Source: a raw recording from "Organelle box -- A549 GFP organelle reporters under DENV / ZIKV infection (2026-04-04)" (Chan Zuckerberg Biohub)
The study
Live human A549 lung adenocarcinoma cells, each well carrying one GFP-tagged organelle marker, were imaged in 3D every 6 h on a spinning-disk confocal, uninfected or infected with dengue or Zika virus, one well per condition for this marker.

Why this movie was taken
It is one of 9 fields from the dengue well (A5), part of a systematic collection and not chosen for what it shows; uninfected (A4) and Zika (A6) fields are the comparisons. Two grey panels show one field. Left: GFP-tagged PNPLA2, a lipid droplet marker, as a maximum projection that may not span the full cell depth, gamma 0.7, fixed contrast, brightest parts can saturate. Right: label-free phase, one plane, reconstructed from brightfield. 0.352 µm per pixel. Five frames, at 0, 6, 12, 18 and 24 h after the first; filming began a few hours after virus was added (exact delay and dose not given). No channel shows which cells are infected. Cells can move, divide or detach unseen between frames. Bleaching, drift and focus are uncorrected. Fields of one well may overlap and are not independent replicates.

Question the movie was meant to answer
In a dengue-exposed well, do the PNPLA2-GFP signal and the cells' number, shape and texture in phase change over 24 h, and if so how?

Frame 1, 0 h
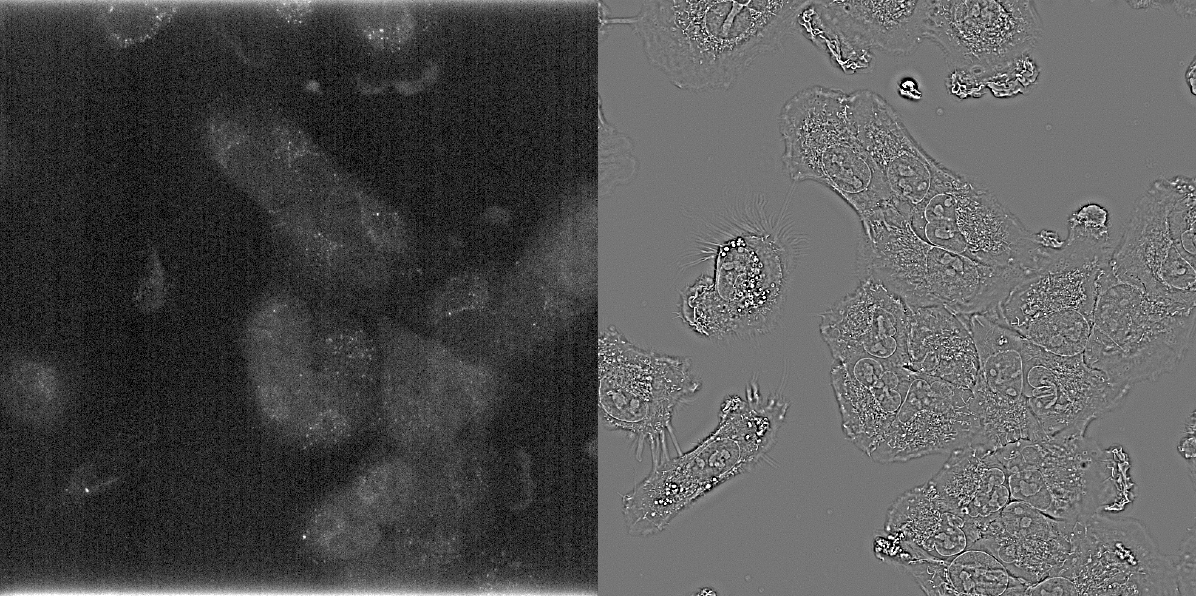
These A549 cells, an epithelial line from human lung adenocarcinoma, store spare fatty acids as triglyceride in lipid droplets. PNPLA2 (ATGL) is the lipase that starts their breakdown: it moves between a cytosolic or ER-associated pool and the droplet surface, where it releases fatty acids for membranes and mitochondrial oxidation. Dengue virus replicates on remodelled ER. In other work its capsid binds droplets and infection raised droplet number in BHK cells (PMC2760139), while virus-triggered lipophagy consumes droplets (PMC10171163), so PNPLA2 distribution might shift either way as infection proceeds.

Now most cells sit in cohesive, flat islands, with intact oval nuclei, distinct nucleoli and granular cytoplasm, so the epithelium looks largely healthy, although about a third of the field is still bare. PNPLA2-GFP is weak and differs between cells: a diffuse haze fills many of them, while small puncta cluster in parts of the cytoplasm in some, probably lipase on droplets, though no separate lipid stain confirms this. Two cells outside the islands look different, with coarse, high-contrast granules; one is compact and fringed by fine radial fibres, which suggests it has retracted from a wider footprint. Several cell margins end in pleated crescents with a faint PNPLA2 haze. These are probably ruffles or folded, withdrawn lamellae rather than corpses, so the island edges are motile. A few small compact bodies may be debris. Virus has been present for only hours, so nothing here can be assigned to dengue.

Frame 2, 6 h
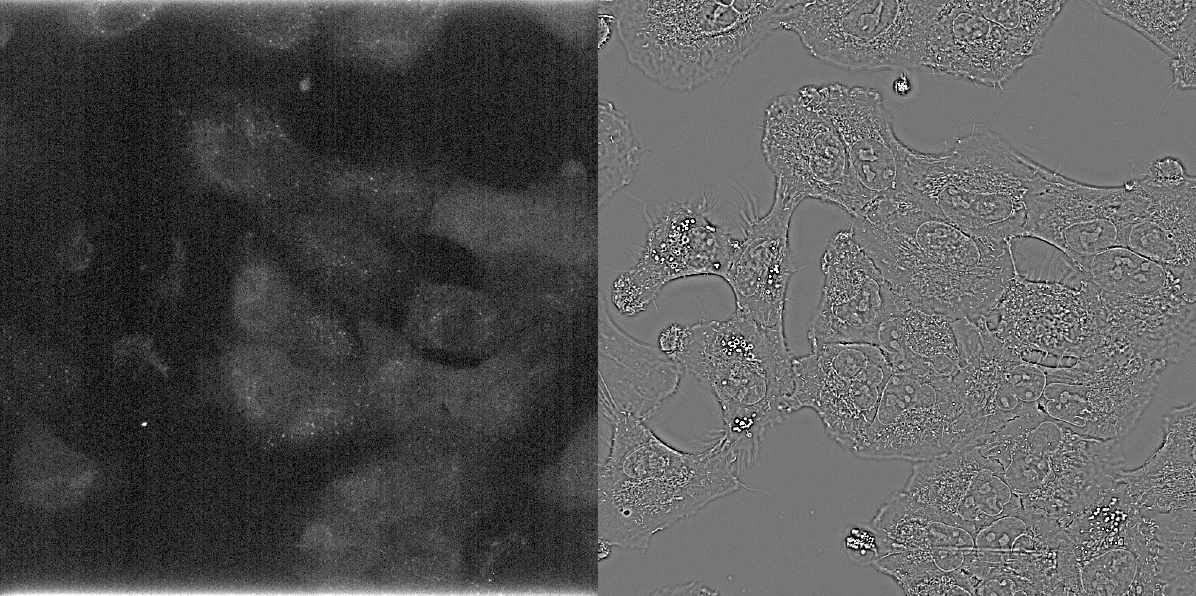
The epithelium is spreading and reconnecting rather than collapsing. Cells at the island margins have extended and joined into a broader network, and bare ground has fallen from over a third of the field to under a quarter. Their smooth, inward-curving free edges suggest actomyosin tension between adhesion points. Coarsely granular cells outside the main island now touch it or each other. If these include the compact fringed cell of 0 h, its retraction was not terminal, but six hours is too long to be sure of identity. Three pleated crescents that edged cells at 0 h are gone, as expected if those folded lamellae unfolded or were taken back in, although detachment is possible.

Within the island, one densely granular cell is flanked by two new gaps, with thin strands still tethering it to neighbours; it may have contracted, or its neighbours may have pulled away. It has a few PNPLA2 puncta around its nucleus. Elsewhere PNPLA2 keeps its mix of haze and clustered puncta, without a consistent shift. The coarse granules are not ringed or filled by PNPLA2, apart from one intense spot within a cluster at the tip of one cell. They look dense rather than watery, so they could be droplets carrying little lipase, or lysosomes. Nothing here is specific to dengue.

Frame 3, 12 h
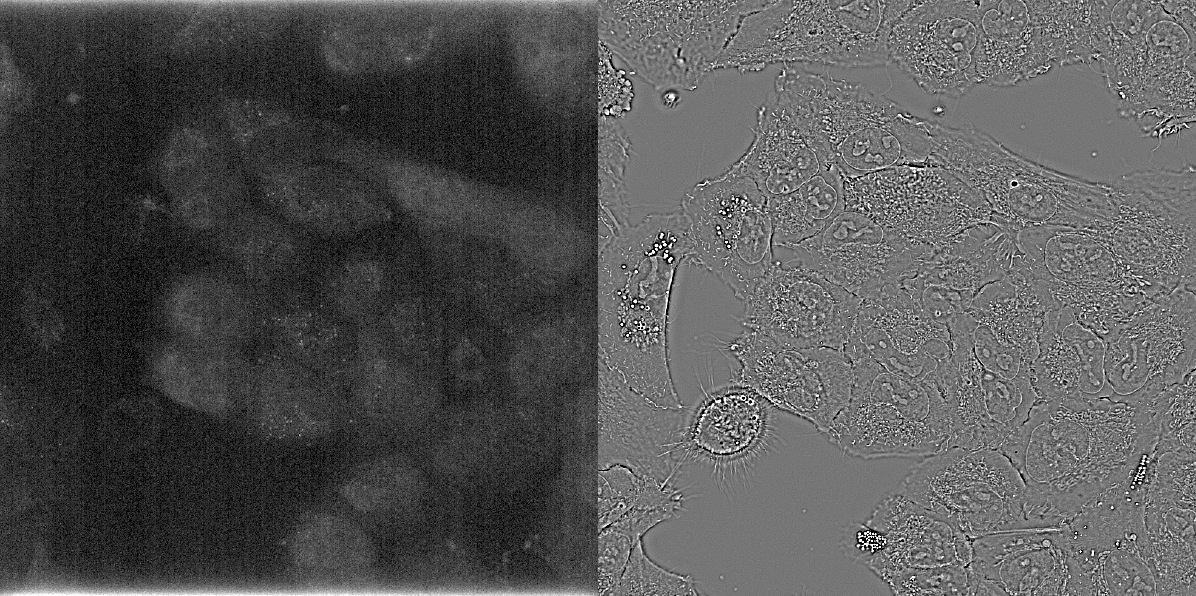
The epithelium is still consolidating: the island's internal gaps have closed and its cells now meet along continuous borders, probably through migration, spreading and re-formed junctions. A densely granular cell now lies flush among its neighbours in the upper island. If it is the one flanked by gaps at 6 h, that contraction or separation was reversible. One coarsely granular cell has joined the island margin and another is stretched flat beside the open space, so coarse granules do not by themselves mark a dying cell.

Just off the island, one cell is compact and rounded, ringed by radial retraction fibres that anchor it to its former footprint. It could be entering mitosis or detaching under stress; without visible chromosomes or a death marker, this frame cannot decide.

PNPLA2 remains a weak haze with small puncta clustered in a few cells. The haze is as bright as before relative to the bare ground, but there are fewer puncta, by roughly a fifth since 6 h. Bleaching alone would be expected to dim the haze too, so focus, cell thickness or fewer lipase-coated droplets are likelier reasons. Nothing shows a coordinated shift of lipase onto or off droplets, or widespread cell damage.

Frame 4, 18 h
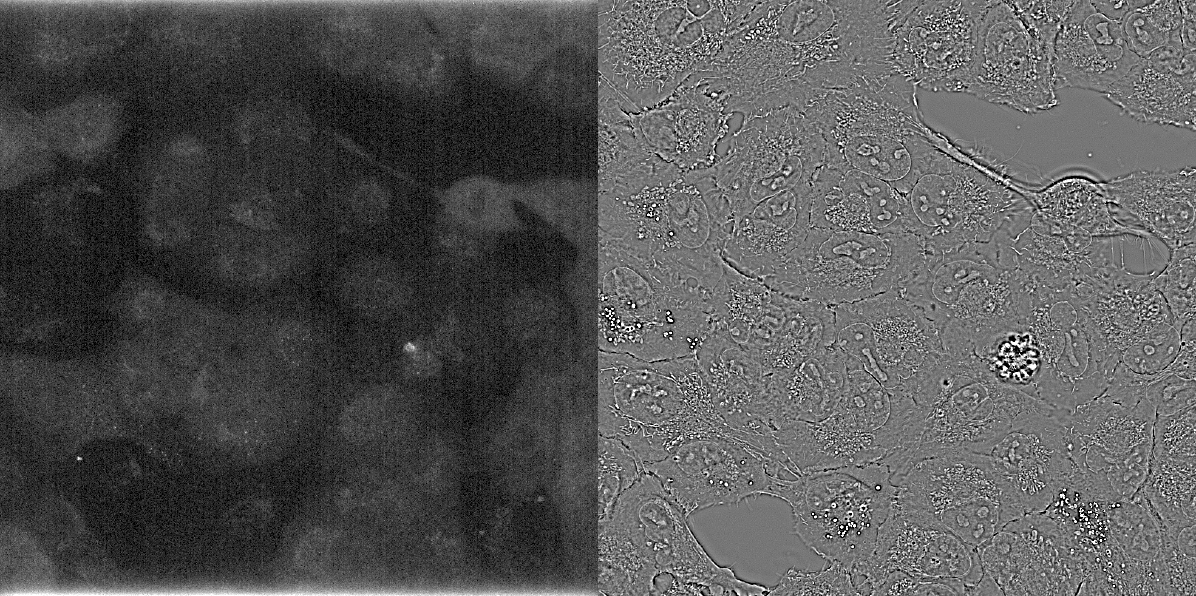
The epithelium is approaching confluence. Cells have closed most of the open space on the left and part of the strip above the island, leaving two smaller gaps that make up only about 4% of the field. Spreading and migration probably did this, perhaps with unseen divisions. The rounded, fibre-anchored cell of 12 h is gone from its site, which flat cells now cover; it may have divided, respread or detached. Several coarsely granular cells now lie flat within the sheet.

Tension is clearest beside the upper gap. A PNPLA2-positive cell, probably the elongated one of 12 h, is now compact and thick, with a thin taut process trailing along the free edge and a small fibre-crossed hole beside it. It probably retracted its tail while neighbours still held it.

One body amid the sheet is tightly blebbed, like an apoptotic cell or its remnant, and coincides with bright signal that could be condensed PNPLA2-GFP or autofluorescence. Elsewhere PNPLA2 stays mostly diffuse, with puncta down again while the haze has not dimmed. Droplet loss, lipase release, focus or cell shape could explain that; bleaching alone fits poorly. One death among many intact cells does not indicate dengue damage.

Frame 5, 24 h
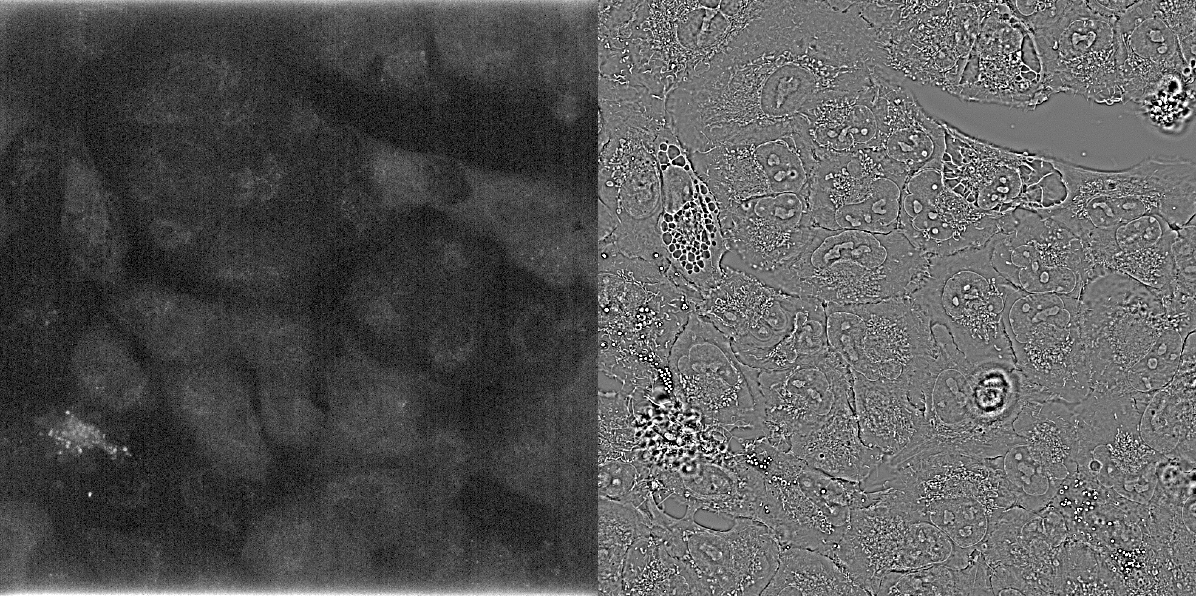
The epithelium is still closing, but a few cells now show overt stress. The lower-left gap has shrunk to small slits. Beside the upper gap the taut process and fibre-crossed hole have gone and the free edge is smooth again, yet the cell there has not recovered: a PNPLA2-positive cell, probably the one that contracted at 18 h, now has a net-like cytoplasm of strands and clear spaces.

This is part of a new state. A second cell across the gap also has clear chambers beside a granular centre, and one on the left is packed with clear vacuoles around its nucleus, many about 1.5 to 2.5 µm wide. In the left cell and the net-like cell, PNPLA2 haze fills the remaining cytoplasm and is dimmer inside the clear spaces, without bright rims. That argues against lipase-coated droplets; watery compartments such as swollen ER or endolysosomes are likelier, although the net-like cell's largest space could be a pocket between cells. In other work Zika virus causes ER-derived vacuolation (PMC6971992), but other stresses can too.

At least two new clumped, granular bodies look like dying cells or debris. The lower-left one carries bright puncta, perhaps concentrated PNPLA2-GFP or autofluorescence. The earlier blebbed body, or another nearby, is now compact with only a weak spot of signal.

Elsewhere PNPLA2 remains weak, with small perinuclear clusters. Overall, the sheet filled in without a coordinated lipase shift; late damage is local and cannot be attributed to dengue from this field alone.

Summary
A549 cells store fatty acids in lipid droplets, from which PNPLA2 (ATGL) releases them for membranes and oxidation. Dengue replicates on remodelled ER and, in other work, uses these droplets for assembly (PMC2760139). At 0 h the cells formed separate, mostly healthy islands with ruffled or folded margins, and PNPLA2 as a weak haze plus puncta clustered in some cells. By 6 h the islands had extended and joined, although gaps flanked one densely granular cell. By 12 h those gaps had closed, and one rounded cell stood on radial retraction fibres. By 18 h the sheet was nearly confluent, a PNPLA2-positive cell had contracted behind a taut process at the upper gap, and one blebbed body had appeared. At 24 h the sheet had filled in further, but one cell was packed with clear vacuoles, two had net-like cytoplasm with clear spaces, one of them probably the contracted cell, and new clumped bodies looked dying or dead. Migration, spreading and probably division drove the closure. PNPLA2 showed no coordinated relocation.

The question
The movie answers partly. In phase, bare ground fell from over a third of the field to about 2% as cells filled a near-continuous sheet, with most nuclei and cytoplasm still intact at 24 h. Three uninfected fields from one well also filled in, to between almost none and about 8% bare, so closure is not a dengue effect. Division and immigration cannot be separated. Texture changed locally, mainly through vacuolated cells at 24 h. Comparable cells were present at 24 h in a second dengue field and a Zika field but in none of the three uninfected fields. That makes a link with infection plausible, though with one well per condition and no infection marker it is not proof. PNPLA2 haze stayed weak and uneven and did not fade. Detected puncta fell by about 40% to 18 h and recovered slightly at 24 h, partly through the bright clumped body. Puncta also became sparser by 12 h in the uninfected fields, so this is no evidence of a dengue-driven lipase shift. The brightest signals at 18 and 24 h are tied mainly to apparent dying cells or debris.

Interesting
1. Clear vacuoles fill one cell at 24 h, and two others have clear spaces, without bright PNPLA2 rims. The vacuoles are certain; swollen ER or endolysosomes are guesses. Their presence in the sampled virus-exposed fields and absence from the sampled uninfected ones is the strongest hint of infection here. LAMP1, ER and neutral-lipid labels with dengue NS3 or dsRNA staining would identify them and test for infection, and blinded scoring of replicate wells would test the link.

2. Cells with coarse, dense granules recur at every time point, and some lie flat within the sheet, so this state is compatible with attachment. Similar granules occur in an uninfected field, so they are not specific to infection. They could be droplets poor in PNPLA2, or lysosomes; identity is uncertain. Lipid dye plus LysoTracker, with imaging every 10 min, would identify them and follow each cell's fate.

3. The clumped body at 24 h carries intense puncta. Dying cells may concentrate PNPLA2-GFP, or debris may autofluoresce; the signal is clear but its source is not. Such bodies are not unique to virus, since blebbed bodies also appear in an uninfected field. Untagged cells, a second emission channel, and caspase and membrane-integrity dyes would distinguish these.

